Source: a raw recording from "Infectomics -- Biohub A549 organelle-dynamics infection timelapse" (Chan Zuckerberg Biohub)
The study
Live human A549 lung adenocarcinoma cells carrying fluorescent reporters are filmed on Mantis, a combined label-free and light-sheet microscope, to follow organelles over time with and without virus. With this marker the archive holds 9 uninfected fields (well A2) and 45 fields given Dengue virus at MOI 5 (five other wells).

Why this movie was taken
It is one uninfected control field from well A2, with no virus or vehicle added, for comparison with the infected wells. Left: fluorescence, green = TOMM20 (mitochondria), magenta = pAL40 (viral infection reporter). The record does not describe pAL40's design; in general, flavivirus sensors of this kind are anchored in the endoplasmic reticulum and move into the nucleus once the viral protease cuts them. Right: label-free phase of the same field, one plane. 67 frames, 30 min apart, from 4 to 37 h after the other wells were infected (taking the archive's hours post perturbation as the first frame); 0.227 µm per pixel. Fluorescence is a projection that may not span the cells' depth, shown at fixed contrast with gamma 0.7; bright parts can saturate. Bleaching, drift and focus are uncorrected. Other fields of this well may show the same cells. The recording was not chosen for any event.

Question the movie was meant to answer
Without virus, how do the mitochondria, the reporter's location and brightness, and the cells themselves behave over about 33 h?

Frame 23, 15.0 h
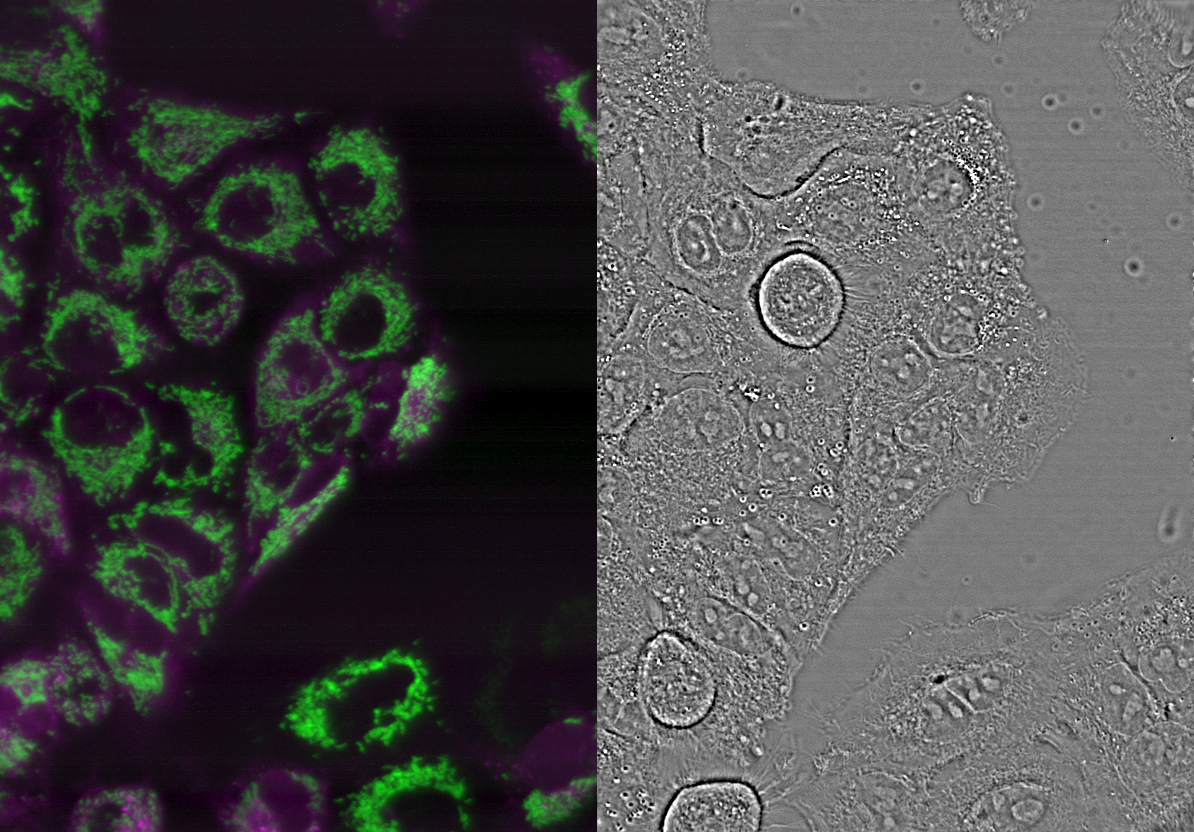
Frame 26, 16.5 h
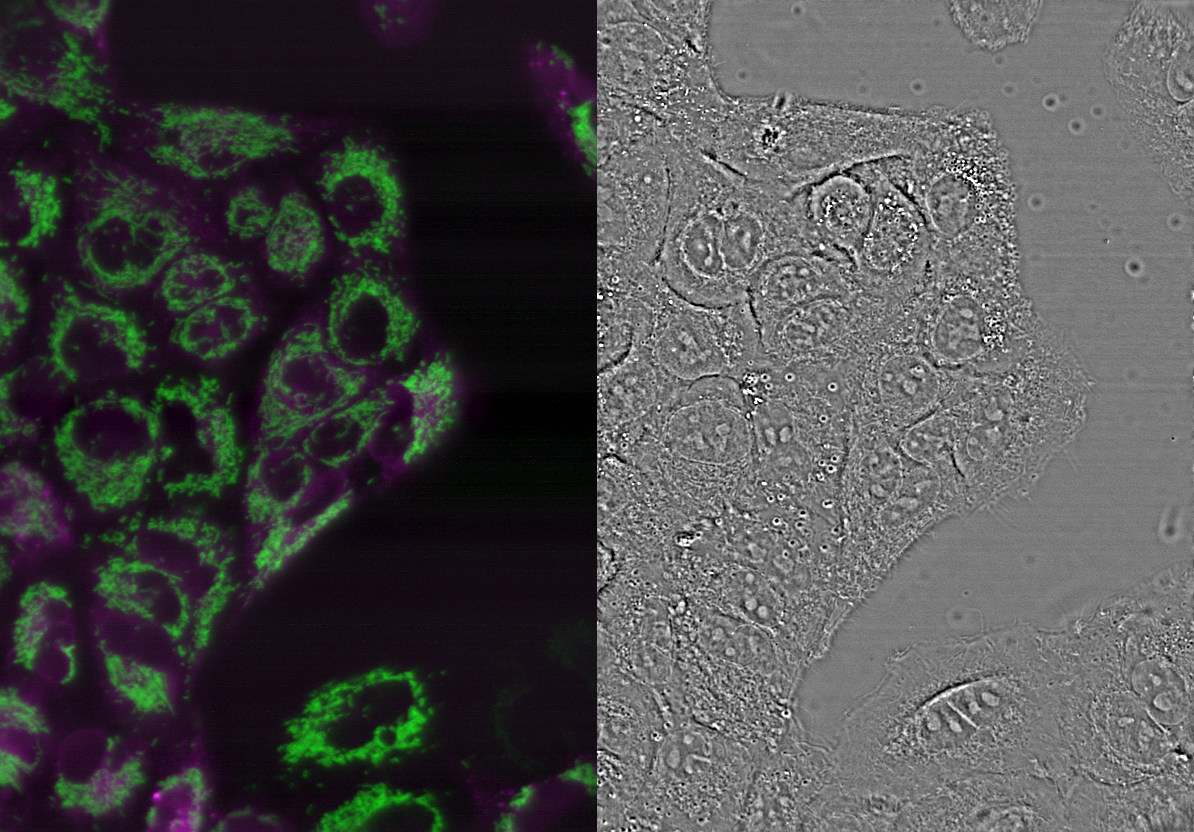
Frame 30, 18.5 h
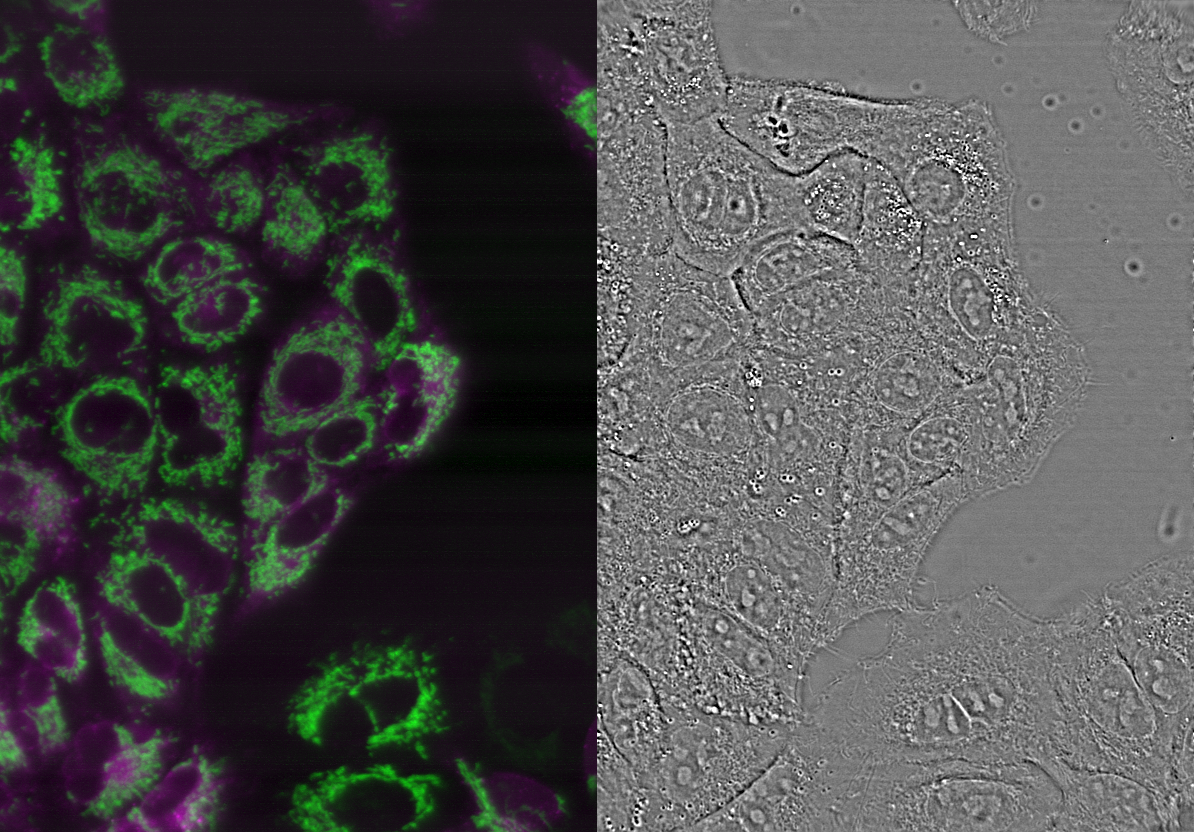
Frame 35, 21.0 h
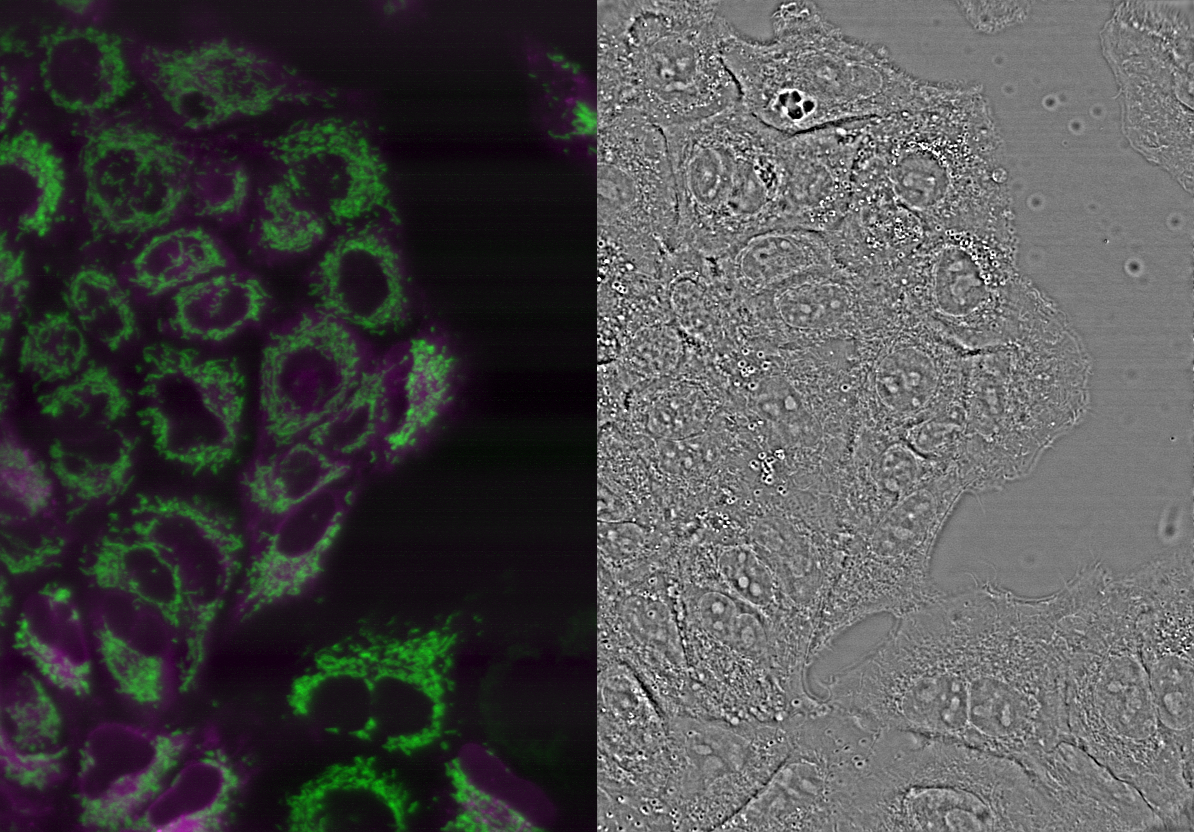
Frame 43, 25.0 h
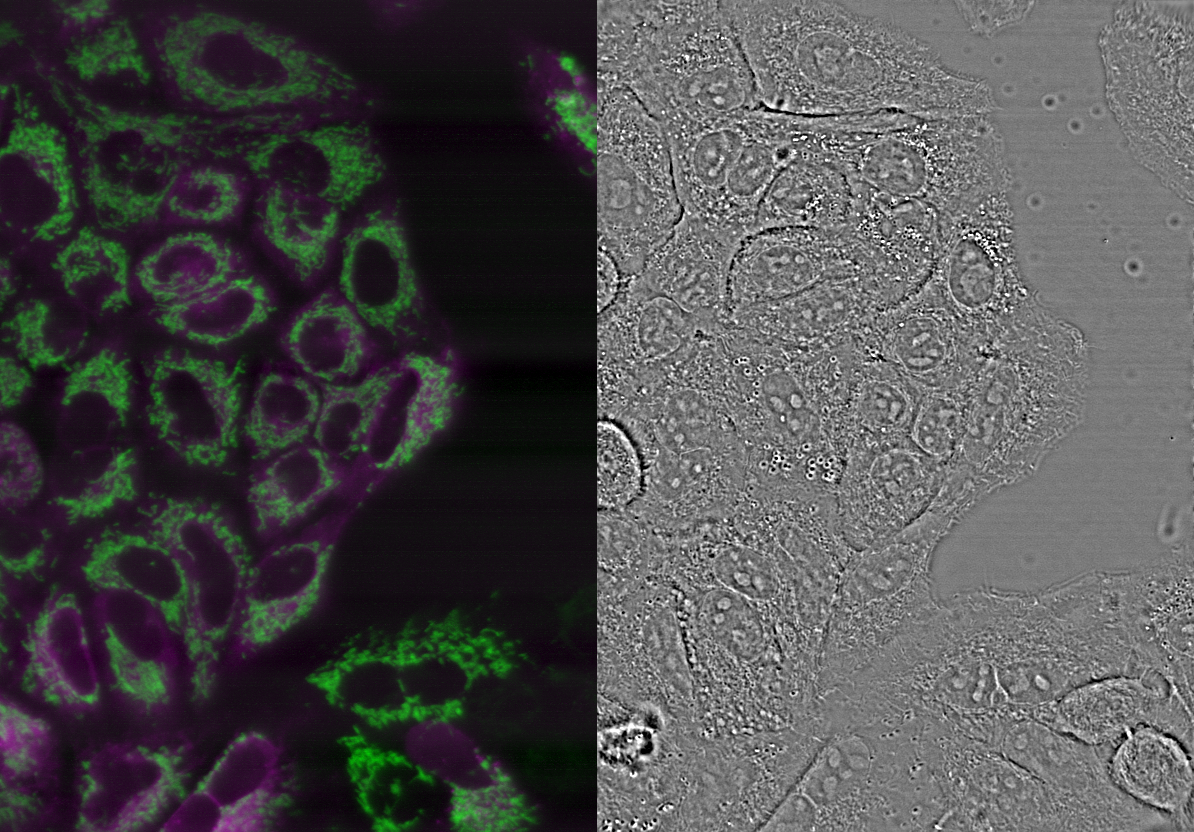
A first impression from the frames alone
Uninfected nucleus with a lasting, even pAL40 fill. Frames: a smooth, puncta-free, mitochondria-free reporter signal follows one nuclear outline for many hours (clearest at about 23-27 h). It stays below the perinuclear reporter but above the thin cytoplasm nearby. Established: an uncut ER-anchored flavivirus sensor should stay out of the nucleus. Inference: a little reporter may be cleaved or lose its anchor without virus, perhaps in high expressers, or reporter ER may lie over a flat nucleus. Either would set the false-positive floor for the infected wells.

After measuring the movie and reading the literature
Faint reporter glow fills an uninfected nucleus
In a culture never given dengue virus, one cell and its apparent daughter show a faint, smooth infection-reporter glow across the nucleus, but the glow is no brighter than over other uninfected nuclei and stands out largely because the cell's reporter is heaped on one side.

The tests that would decide this, optical sections and an uncleavable sensor, cannot be run here, so the cause is untested. What can be said concerns one cell lineage in one well.

An uncut ER-anchored flavivirus sensor should stay outside the nucleus, so a filled nucleus without virus would matter for scoring infected wells. The picture is real. A smooth, sharp-edged reporter area with few mitochondria is followed from 12.5 h to about 35 h and matches a nucleus with nucleoli in phase. In 9 of 9 measured frames it is brighter than thin cytoplasm on its free side (66-92 against 19-40 units), and in 8 of 9 dimmer than the puncta-rich zone. It is not one nucleus throughout: the fill vanishes at 17-17.5 h while a cell rounds up there, and two filled nuclei follow, which I read as a division. Background bands make late brightness unreliable.

The level is ordinary. In 10 of 10 frames the background-subtracted signal (50-85) lies within the 5-95% range of 80 uninfected measurements (20-120, median 62), and 23 of those 80 also exceed their dim surroundings. One result goes the other way: relative to bright surroundings, the candidate exceeds every uninfected measurement in 4 of 10 frames (and falls as low as 0.35). That ratio depends on how much one-sided reporter falls in the sampled ring, but a true excess is not excluded. The same measure gives a median of 173 in two infected fields, with 13 of 17 nuclei above the uninfected maximum ratio. Most infected nuclei brighten over hours; the candidate does not, making stray infection unlikely, though dim infected nuclei overlap it in level.

The best account, about 60% likely, is an ordinary low nuclear signal exposed by a lopsided cell. Projection could have produced part or all of it, by adding envelope or overlying ER to the nuclear area. Uninfected nuclear signal scales with surrounding reporter (r=0.81), which fits projection and leakage equally. The sharp edge, flat plateau and missing ring lean towards some soluble reporter, but only weakly, because most comparison nuclei lack a separate ring too. Nucleolar contrast and the mitotic frames did not settle it.

The record reports nothing on this. The nearest paper opened, a Zika reporter study in A549, already quantifies the nuclear fraction in uninfected cells, and a dengue reporter study corrects for nuclear background; both report no translocation in mock cultures. What remains is one followed example and a modest caution, inferred from these fields: 'nucleus brighter than adjacent thin cytoplasm' alone is a poor infection criterion in lopsided cells.

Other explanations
1. Cell-specific excess of soluble reporter, released without virus: about 20%. For: ratio above all 80 uninfected measurements in 4 of 10 frames; flat fill with sharp free edge; two filled nuclei after the apparent division. Against: absolute level ordinary in 10 of 10; mitosis test inconclusive (frame 29 dark area 71, frame 30 nucleus 79).
2. Nuclear-envelope or overlying ER reporter, projected, as the whole cause: about 15%. For: the data are a projection; r=0.81. Against: no clear ring on the free side; but this is weak, since most comparison profiles also show no separate ring.
3. Stray infection: about 3%. For: resembles early, weakly positive infected cells, and infected nuclear levels overlap the candidate at the low end (5th percentile 70). Against: the signal stays flat or falls over about 20 h, where most infected nuclei brighten, and the cell appears to divide.
4. Banding, display or bleaching as the whole cause: about 2%; a moving outline matched to phase argues against it.

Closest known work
Nearest: PMC5850402 (passages opened): A549 cells with an NS4B-anchored ZIKV NLS-GFP reporter; plots nuclear/total GFP per cell in uninfected and infected cells, and reports no translocation in mock movies. Same: cell line, reporter type, uninfected nuclear fraction measured. Differs: Zika reporter; no filled uninfected nucleus described in the passages read.
PMC9640912 (passages opened): FlavER in U2OS with DENV; corrects for 'non-specific fluorescence signal in the nucleus from the widefield microscope' and plots mock cells over time (caption of Fig. 7C); no translocation in mock. Same: uninfected nuclear background recognised. Differs: attributed to optics; other cell line.
PMC5697845 (passages opened): DENV Cre sensor with punctate background EGFP and <1% HRP-positive mock cells. Differs: amplifying readout.
PMC7851548: tried, not available.
Left as new: only this one lineage's followed example.

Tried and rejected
Ray-based ratio: unstable for the candidate (0.69-3.25), because the cell is lopsided; replaced by checks. Nucleolar correlation: uninformative (candidate -0.02 to 0.34; comparisons -0.11 to 0.33). Ring versus plateau: little power. Masks leaked in field_A_2_001001 (328-834 µm²); those profiles are not used. Mitosis as a test of soluble reporter: frame 28 cytoplasm 136, dark area 36, frame 29 dark area 71 against cytoplasm 73, frame 30 nucleus 79; inconclusive, since a rounded thick cell also brightens. Five of nine uninfected fields and the z-stack were not examined.

